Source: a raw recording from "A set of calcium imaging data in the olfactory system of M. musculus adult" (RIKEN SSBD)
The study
In vivo two-photon GCaMP imaging of sensory neuron cell bodies, their axon terminals in olfactory bulb glomeruli, and mitral/tufted cells, comparing activity during nasal airflow (natural breathing, artificial sniffing or continuous flow) and during odors at several dilutions.

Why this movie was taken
It is one trial of a series on mechanosensory (airflow) responses, not chosen for what it shows. It films olfactory sensory neuron cell bodies in the olfactory epithelium of a living mouse; the site and the use of an unnamed odor are inferred from the folder name 'OE_odor'. GCaMP (variant not recorded) brightens when calcium rises. Both panels show the same 509 x 24 µm strip, 0.66 µm per pixel. Top: gray fluorescence. Bottom: dF/F against the 42-47 s mean; black no change, red to yellow to white increases, blue to cyan decreases. Artificial sniffing, one cycle per 0.6 s (inferred). Odor onset is not recorded; about 49 s is inferred from other trials in the series. Frames are 0.106 s apart, each the mean of 3 scans, covering 30.0-59.8 s of a 60 s recording. There is no motion or bleaching correction, and airflow may move the tissue.

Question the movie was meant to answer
Does calcium in these cell bodies change during artificial sniffing or around the inferred odor time, and if so in which cells and when?

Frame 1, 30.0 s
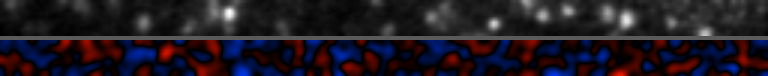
The strip samples olfactory sensory neurons in the nasal epithelium of a living mouse. Each is a bipolar cell whose dendrite ends in cilia bathed in mucus and whose axon runs to a glomerulus in the bulb. From other work, each mature neuron expresses essentially one odorant receptor. Receptor binding raises cAMP through Golf and adenylyl cyclase III; cyclic-nucleotide-gated channels then admit calcium, and anoctamin-2 chloride current adds depolarization. Spiking opens voltage-gated calcium channels in the soma, which is probably much of what GCaMP reports here. Some of these neurons also respond to airflow pressure through the same cAMP cascade, so sniffing alone could drive a subset, and an odor could add to or mask that drive.

At 30.0 s a dozen or more rounded cell bodies stand out, a few much brighter than their dim neighbors. That may reflect higher resting calcium, more GCaMP or better focus, so brightness alone does not identify active cells. Relative to the later 42–47 s reference, small increases and decreases are interspersed along the strip and mostly do not follow the somata, as expected from noise or slight tissue movement. No cell shows a convincing response yet, and one frame cannot reveal sniff-locked rhythm.

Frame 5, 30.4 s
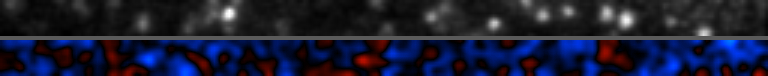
The sensory neurons show no calcium response that can be assigned to particular cells over these 0.4 s, about two-thirds of the inferred sniff cycle. Signal rises modestly at 30.2 s, mainly toward one end of the strip, then falls below reference almost everywhere by 30.4 s, in the dim tissue between somata as well as in them. Neurons with different receptors should not all lose calcium together, and GCaMP usually takes hundreds of milliseconds to decay, so a swing this fast and shared is more likely airflow shifting the epithelium slightly in focus, or noise, than a synchronized drop in firing.

One soma, the dimmer of a close bright pair, dips at 30.2 s and is slightly above reference by 30.4 s. A dip and recovery within 0.2 s is again probably displacement. Whether either change is sniff-locked depends on its recurring every 0.6 s, in the same cells.

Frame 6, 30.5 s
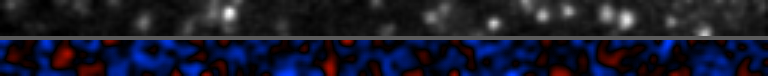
The sensory neurons still show no calcium response that can be assigned to particular cells. The shared dip of 30.4 s is already lifting in places, most clearly in dim tissue at one end of the strip that holds no bright soma, though most of the strip stays slightly below reference. Small increases and decreases have rearranged within 0.1 s without following cell outlines. Calcium clearance and GCaMP unbinding are too slow to redraw the pattern this quickly, so photon noise and slight tissue movement remain the likelier causes.

The dimmer soma of the close pair remains slightly above reference, but the patch has changed shape and now reaches toward its brighter neighbor. A small lateral shift could produce that at the edges of bright cells, so it is not yet evidence of firing. If its 30.2 s dip was sniff-locked, it should recur near 30.8 s.

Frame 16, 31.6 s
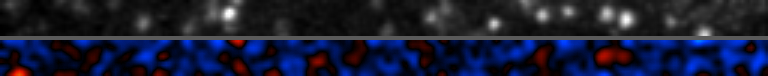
The epithelium appears to be moving with the sniff rather than responding as a population of neurons. Signal across the strip, including the dim tissue between somata, recovers by 30.7 s, sinks around 31.1 s, rises at 31.3–31.4 s and sinks again by 31.6 s. Together with the 30.4 s dip this gives a spacing close to the inferred 0.6 s cycle, so random noise is now a weaker explanation for the shared swing. Airflow pressure probably shifts the tissue through the focal plane.

The dimmer soma of the close pair runs opposite to that swing, falling near 30.7 s and at 31.3–31.4 s but sitting above reference at 31.1 and 31.6 s. Its predicted dip thus roughly recurred. When low the cell body looks drawn out and diffuse, and when high it is more compact and rounder, as a cell leaving and re-entering focus would be. That favors displacement, though a small sniff-locked calcium signal is not excluded. No soma builds calcium from cycle to cycle.

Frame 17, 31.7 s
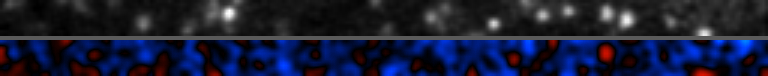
The sensory neurons show no new calcium response that can be assigned to particular cells. The low phase of the shared swing persists, with most of the strip still slightly below reference, including dim tissue between somata. The small patches among them have rearranged again within 0.1 s, too fast for calcium clearance.

The dimmer soma of the close pair stays above reference, but the increase no longer reaches toward its brighter neighbor and is now confined to a round area over the cell body. That fits a whole-cell signal better than an edge artifact, yet a soma moving into sharper focus would look the same, and it has been high in earlier low phases too. A bright soma cut off by the strip's border also rises slightly; a small shift bringing more of that cell into view is probably enough to explain it. If both follow tissue movement, they should fall as the surrounding tissue recovers.

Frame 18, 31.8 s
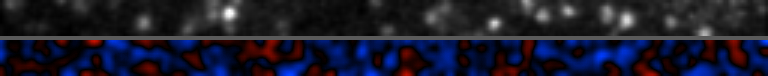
The epithelium is moving back toward its earlier position, and the two somata that stood out at 31.7 s have lost their increase. Dim tissue between cell bodies partly recovers, with patches above reference now scattered along the strip. Meanwhile the dimmer soma of the close pair fades and drops below reference, and the soma cut off by the strip's border also dims.

Both cells thus fell as the surroundings rose, as predicted if tissue movement carries them in and out of view. The speed supports this: a whole-cell calcium signal should outlast one 0.1 s step, because GCaMP normally releases calcium more slowly and the soma must also clear it. The rounder patch at 31.7 s was therefore probably better focus on that cell rather than firing. A small airflow-driven calcium component could still lie beneath the movement, but no neuron holds an increase that would reveal it.

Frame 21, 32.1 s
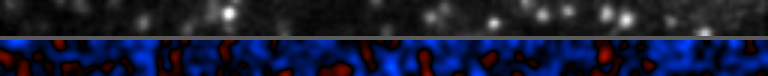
The epithelium enters another low phase of the shared swing, and again the dimmer soma of the close pair rises against it. The recovery at 31.8 s stayed partial: patches above reference thin out through 31.9–32.0 s, and by 32.1 s most of the strip is lower, including dim tissue without bright cell bodies. The swing therefore varies from cycle to cycle.

The dimmer soma shows no increase of its own at 31.9–32.0 s, then is above reference at 32.1 s over a patch matching its cell body. With its earlier highs near 30.4, 31.1 and 31.6 s, this suggests a rhythm of roughly one sniff. A sniff-locked calcium signal would recur like this, but so would focus shifts. Small increases also lie along the same flank of a few other bright somata at 32.1 s, which hints at a slight sideways shift and favors movement. No neuron accumulates calcium across sniffs.

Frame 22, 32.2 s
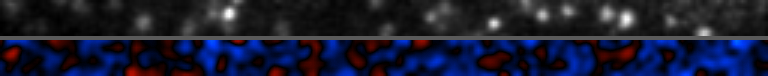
The sensory neurons remain without a sustained calcium response, and the epithelium is still mostly in its low phase, with more scattered patches above reference than at 32.1 s. One dim soma away from the close pair shows how little these patches say about firing: the cell body stays below reference, though less so, while a new increase lies along its flank and in the dim tissue around it. A neuron raising its calcium should brighten across the soma, so a sub-cell-width shift or noise is likelier.

The dimmer soma of the close pair stays above reference for a second frame, but its patch now extends toward the brighter neighbor. It took a similar shape at 30.5 s, one frame after an earlier rise. Two neurons could share an airflow response, but a joint sideways shift would also join their edges. Another bright soma, still above reference, also has a broader patch; it counts as a candidate only if the increase outlasts the tissue's recovery.

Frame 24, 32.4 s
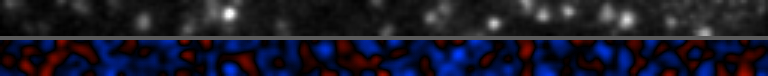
The epithelium swings back out of its low phase, and neither soma flagged at 32.2 s keeps its increase. The dimmer soma of the close pair rises further at 32.3 s, with the strongest part of its patch over the cell body, while most surrounding tissue is still low. By 32.4 s that increase is gone and the soma looks fainter and more diffuse, just as patches above reference spread through the dim tissue, including an end of the strip with no bright soma.

Three consecutive high frames (32.1–32.3 s) could suit a brief sniff-driven calcium rise, but losing the peak within 0.1 s is too abrupt for GCaMP and somatic clearance. The blurring and opposed timing again favor the cell leaving focus as airflow moves the tissue.

The other bright soma had already lost its broad patch at 32.3 s, before the recovery, so it no longer counts as a candidate; noise or a small shift probably explains it.

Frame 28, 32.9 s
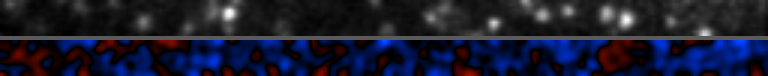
The epithelium completes another cycle of airflow-linked movement, and no sensory neuron builds up calcium. Much of the strip, including dim tissue between somata, rises above reference at 32.5–32.7 s, then drops abruptly at 32.8 s and stays low at 32.9 s. The dimmer soma of the close pair does the reverse: faint and below reference through 32.7 s, then above it at 32.8–32.9 s, when its round outline returns and the increase covers the cell body. This is about its fifth high at roughly 0.6 s spacing, so a sniff-locked rhythm now looks fairly secure, though its cause does not.

A soma far along the strip is sharper at 32.5–32.7 s and blurred afterward, opposite to the pair. Somata at different depths would enter and leave focus in turn like this as pressure displaces the tissue. Neurons responding at different sniff phases remain possible, but would not explain the matching loss of sharpness.

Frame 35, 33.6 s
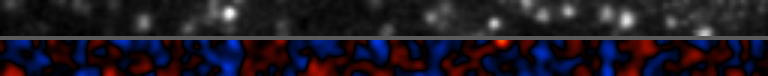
The epithelium completes another sniff-length cycle of movement, and the sensory neurons still show no lasting calcium response. Dim tissue between somata recovers unevenly at 33.0–33.2 s, sinks again at 33.4–33.5 s, about 0.6 s after the previous low, and partly recovers by 33.6 s. The dimmer soma of the close pair fades and blurs near 33.1 s, peaks at 33.5 s as a compact cell body, then drops below reference at 33.6 s.

A neighboring soma now joins it, becoming rounder and brighter at 33.5 s and more diffuse one frame later. Shared airflow sensitivity could pair two neurons, but losing brightness and sharpness together within 0.1 s favors similar depth in moving tissue. The soma far from the pair stays in opposite phase, faint at 33.4–33.5 s and clearer at 33.6 s.

The strongest increase at 33.6 s lies in dim tissue at the strip's border, outside any visible soma, so it is probably noise or displacement.

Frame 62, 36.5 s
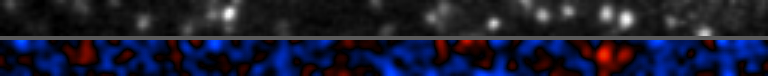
The sensory neurons go through about five more inferred sniff cycles without accumulating calcium, and the dimmer soma of the close pair still alternates with the surrounding tissue. It is compact and above reference once in every cycle, near 34.0, 34.6, 35.3, 35.8 and 36.5 s, when much of the dim tissue is low. That spacing averages 0.60 s, matching the inferred sniff. At 35.5 s it is fainter, blurred and below reference, while the dim tissue beyond the pair recovers. Its increase at 36.5 s looks no stronger than at 34.6 s, so successive sniffs are not adding up.

Its brighter neighbor shares part of the rise at 34.0 and 36.5 s. The two could share airflow sensitivity, but lying at similar depth in moving tissue remains likelier. Increases around other somata, including a dim mid-strip group at 34.6 s, do not persist. Because the pair swings more than other cells, a small airflow response would be especially hard to separate from movement there.

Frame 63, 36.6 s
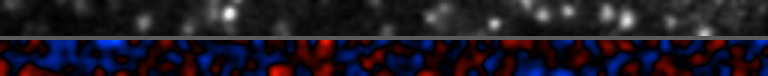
The epithelium leaves its low phase within 0.1 s, and the dimmer soma of the close pair loses its increase in the same step. The cell body is fainter and more diffuse than at 36.5 s, and its brighter neighbor no longer shares a rise. Meanwhile, patches above reference spread through the dim tissue, including the far end beyond the pair, which had been almost uniformly low. This repeats the opposed timing seen at 32.4 and 33.6 s. GCaMP and somatic calcium clearance would probably leave some of a real rise behind, so a focus shift driven by airflow remains the better explanation.

The strongest increases now lie in a different region. One overlaps a dim soma near the strip's border, and the other lies in dim tissue with no obvious cell body. The first could be a neuron beginning to respond, but a single frame at the border is equally compatible with movement or noise; it would need to persist through the next low phase.

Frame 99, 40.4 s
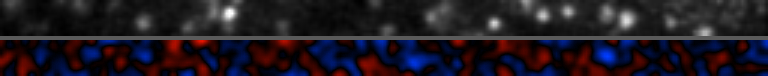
The sensory neurons show no sniff-by-sniff calcium build-up over roughly six inferred cycles. The dimmer soma of the close pair keeps its rhythm, rising near 37.1, 37.6, 38.2, 38.8, 39.3 and 40.1 s and dipping between, with no trend in its average level.

The clearest excursion is at 37.2 s, when dim tissue rises along much of the strip, most beyond the pair, while both somata of the pair drop and a nearby soma dips. By 37.8 s this has largely subsided. Opposite changes in cell bodies and surrounding tissue again favor a larger airflow-driven displacement over a shared neuronal response. The dim border soma flagged at 36.6 s did not hold its increase: it is back near or below reference until it rises again with this same tissue excursion, so it no longer counts as a candidate.

One bright mid-strip soma behaves differently. Between about 37.5 and 40 s it climbs from roughly 5% below reference to slightly above it, keeps its place and hardly swings with the sniff, while its neighbors do not follow. That could be a small spontaneous calcium rise, but a slow focus change is not excluded.

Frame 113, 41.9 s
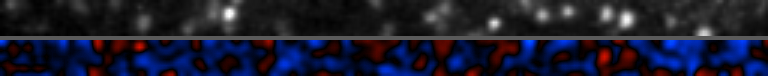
The epithelium keeps moving with the sniff, and no sensory neuron develops a large calcium increase. The dimmer soma of the close pair is faint and well below reference at 40.4 s, rises weakly near 40.5 s, and both somata are below reference again at 40.8–40.9 s. The pair then rises at 41.1–41.2 s as most of the strip sinks, and again at 41.8–41.9 s, when the dimmer soma is compact and the tissue beyond, including a dim soma's surroundings, falls furthest. Between them, by 41.3 s, that far tissue had recovered and the pair's increase had broken up. The spacing stays close to the inferred sniff, though the size of the swing varies from cycle to cycle.

The dimmer soma's rhythm thus persists about ten seconds on, looking no stronger than before, so the cell shows neither build-up nor obvious adaptation. The matched change in sharpness still favors focus shifts, though a small airflow-driven calcium signal could lie beneath them. The bright mid-strip soma that crept up by about 39 s is still slightly raised, by only a few percent.

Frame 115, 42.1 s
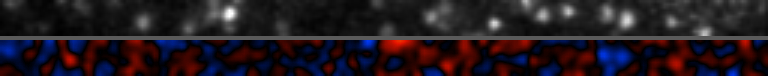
The epithelium leaves its low phase within 0.1 s, and the close pair of sensory neurons loses its increase in the same step. By 42.0 s both somata are below reference and the dimmer one is blurred; they stay low at 42.1 s. Meanwhile the dim soma just beyond them becomes more distinct and its surroundings rise, while the bright soma cut off by the border fades. Neurons tuned to different sniff phases could alternate, but reciprocal sharpening and blurring on this timescale favors cells at different depths crossing the focal plane as pressure changes.

Dim tissue brightens most near mid-strip at 42.1 s, beside rather than over a faint soma, so one frame does not make that cell a candidate.

The recording has now entered the 42–47 s reference period. Because sniffing presumably continues through it, any steady airflow-driven calcium would be absorbed into that baseline; a lack of lasting increase therefore does not exclude tonic activity.

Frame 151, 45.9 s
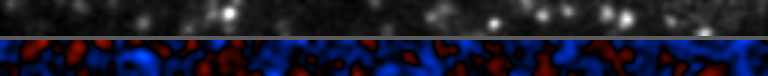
The sensory neurons show no lasting calcium increase through most of the reference period, and the apparent slow change is probably the sniff rhythm sampled at a drifting phase. These views fall about 0.64 s apart, so against a 0.6 s cycle each lands slightly later, adding up to roughly a third of a cycle by 45.9 s.

At 44.0 s much of the dim tissue is raised while the dimmer soma of the close pair is blurred and well below reference. By 45.9 s most tissue has sunk and that soma is clearer and back near reference. An isolated soma far from the pair goes the other way, raised at 44.0 s but faint and clearly below reference at 45.9 s. Falling calcium in that neuron is possible, but the surrounding tissue falls too, and earlier views showed a far soma out of phase with the pair, so movement between focal depths remains likelier.

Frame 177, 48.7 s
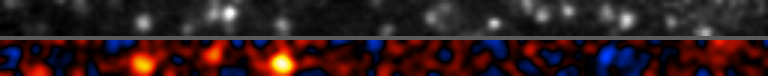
Three olfactory sensory neurons now appear to begin a genuine calcium response. A previously faint soma leads, rising from about 48.35 s to roughly 70% above reference by 48.7 s as its cell body becomes compact and distinct. A dim soma beside a bright neighbor starts at nearly the same time and climbs frame by frame to almost 30%. The isolated soma starts last, near 48.55 s, and reaches about 40%.

Movement contributes: the close pair is low while dim tissue is raised, a phase that also favors the faint and isolated somata. But 46.3 s, about four sniffs earlier, shows the same phase with only about 11% in the isolated soma and 4% in the faint one, and the soma beside the bright neighbor normally swings by only about 2%. The new increases greatly exceed that swing and are confined to a few cells, favoring receptor-selective activation through cAMP and calcium entry over a shared airflow response.

The same three cells begin to rise at nearly the same time in three other trials of this field, as a timed stimulus would produce. Odor is therefore the probable trigger, although its onset is not recorded and the inferred 49 s is slightly later than the rise. A real response should persist through the next low phase.

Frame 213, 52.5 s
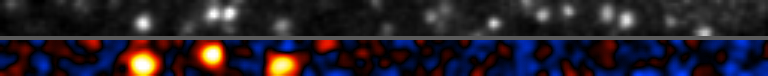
Three olfactory sensory neurons are now in a sustained calcium response. They pass the test of persistence at once: by 49.0 s the tissue is in its low phase, yet all three stay well above reference, as they do through later lows to 52.5 s. Sniffing was already under way, so odor probably drives them, in cells whose receptors bind it.

The time courses differ. Averaged over each sniff, the once-faint soma reaches nearly two-thirds of its maximum within the first cycle and peaks near 51 s. The isolated soma and the one beside a bright neighbor reach only about a quarter at first and climb over five sniffs to a maximum near 51.7 s, when the latter rivals its neighbor. Receptor affinity or odor access could explain the difference. The once-faint soma has declined slightly by 52.5 s, perhaps through calcium–calmodulin adaptation, but most of its sharp drop at that moment is a focus swing.

The responders still ripple with each sniff, in step with the tissue and mostly in proportion to the swing they had before, so a sniff-locked calcium component is not resolved. A fourth, much weaker increase of about 15% builds by 51 s at the strip's border, next to a dim soma cut off by it, and probably belongs to a cell only partly in view. The close pair shows no comparable rise, so its rhythm did not predict odor sensitivity.

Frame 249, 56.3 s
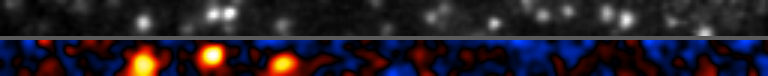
The three responding sensory neurons are still active, but their calcium is declining slowly and at different rates. Averaged over each sniff, the increase shrinks by about a third in the isolated soma and over a quarter in the once-faint soma between 52.5 and 56.3 s, but by only about one-seventh in the soma beside a bright neighbor, which now holds the strongest response. GCaMP alone would probably decay faster than this, so calcium is probably still entering. Odor leaving the mucus or adaptation of the cAMP pathway could slow that entry; odor offset is unknown, so they cannot be separated.

Bleaching or drift would not easily dim these cells so unequally. The decline is overlaid by the sniff swing: the isolated and once-faint somata dip sharply at 55.7 s, when the tissue is low, and rebound by 56.0 s, so single moments exaggerate or hide the loss. The soma beside the bright neighbor moves least with the sniff, which makes its slow decline the most trustworthy. The dimmer soma of the close pair rises at 53.8 and 55.7 s by about 15%, as large as before the response, and still holds no increase. The weak border cell stays about 12% above reference.

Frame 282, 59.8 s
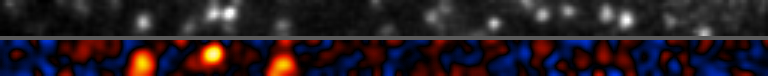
The three responding sensory neurons end the recording still above reference, about 11 s after their calcium began to rise. Averaged over the last sniff, the isolated and once-faint somata keep about half of their peak increase and the soma beside a bright neighbor nearly three-quarters, so it remains the strongest. Such slow, unequal recovery suggests that calcium entry is tapering rather than stopping abruptly, probably as odor clears or the cAMP pathway adapts. Full recovery and odor offset are not captured.

The decline is not smooth. At 56.9 s the isolated and once-faint somata brighten as dim tissue rises and the close pair dips, then both weaken by 57.5 s, and similar swings recur with later sniffs. The third responder shares them only slightly, as it did before the response. A sniff-locked calcium pulse is possible, but the shared tissue change, and a ripple no larger relative to brightness than before the response, favor displacement.

Overall, sustained calcium responses appear in three neurons around the inferred odor time, with a weak fourth at the strip's border that is still about 10% above reference. The close pair still shows only its sniff-rate swing, so an airflow response in these cell bodies remains unproven.

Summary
Olfactory sensory neurons convert receptor binding into cAMP, cation-channel opening and spiking; GCaMP in their cell bodies reports the resulting calcium. From 30 to about 48 s, no neuron held a large calcium increase, though one bright soma crept up by about 6% around 38–40 s. The epithelium instead swung every 0.60 s, matching the inferred sniff, with dim tissue and many somata rising together while the close pair and a few others ran exactly opposite, sharpening when high and blurring when low. Airflow moving cells through focus explains this best. From about 48.4 s, calcium rose in a previously faint soma and one beside a bright neighbor, then from 48.55 s in an isolated soma. The faint soma reached nearly two-thirds of its peak within one sniff; the others climbed over about five sniffs to a maximum near 51.7 s. All then declined slowly. At 59.8 s the faint and isolated somata kept about half of their peak increase, and the third nearly three-quarters. A weak fourth increase, about 10–15%, appeared at the strip's border. Most other visible somata showed no sustained response, as expected if receptor identity selects which neurons an odor activates.

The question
The movie answers partly. Around the inferred odor time the answer is yes: three neurons brighten over whole cell bodies from 48.4–48.7 s, and the increase persists through successive low tissue phases to 59.8 s. The same cells rise at nearly the same time in three other trials of this field, so a timed stimulus, probably odor, is the likely cause; its onset is unrecorded, and no odor-free trial was compared. For sniffing alone the answer is unresolved. The close pair swings by about 10% with every sniff, but with matched focus changes and opposite to surrounding tissue. Almost all of the sniff-rate signal along the strip falls into just two opposite phases, without the lag expected of GCaMP. A small airflow-driven calcium signal could lie beneath that movement, and steady airflow drive would be absorbed into the 42–47 s reference.

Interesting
1. The three main responders lie within about 91 µm of one another along a 509 µm strip, and the weak border cell about 40 µm beyond. This could reflect a receptor-expression zone, local odor access or chance. Confidence is high in the spacing, low in its meaning. Wider imaging with several odors, then receptor transcript mapping, would test it.

2. The responders differ in time course: one rises within a sniff, two over several, and one of those slow risers declines least. The fast riser leads and the same cell declines least in the other three trials too. Receptor affinity, mucus clearance or calcium–calmodulin adaptation could differ between cells. Confidence is high in the order, low in the cause, because odor timing at the cilia is unknown. Known dilutions, with a calcium-insensitive reference fluorophore and an odor sensor, would separate these.

3. Resting brightness did not predict response: the brightest somata stayed unresponsive, while the responders began dim to intermediate. Bright cells might have unsuited receptors, more GCaMP, or raised resting calcium from stress or spontaneous firing. Confidence is high in the observation, low in the cause. Ratiometric or lifetime calcium imaging, an odor panel and forskolin, which raises cAMP directly, would distinguish them.

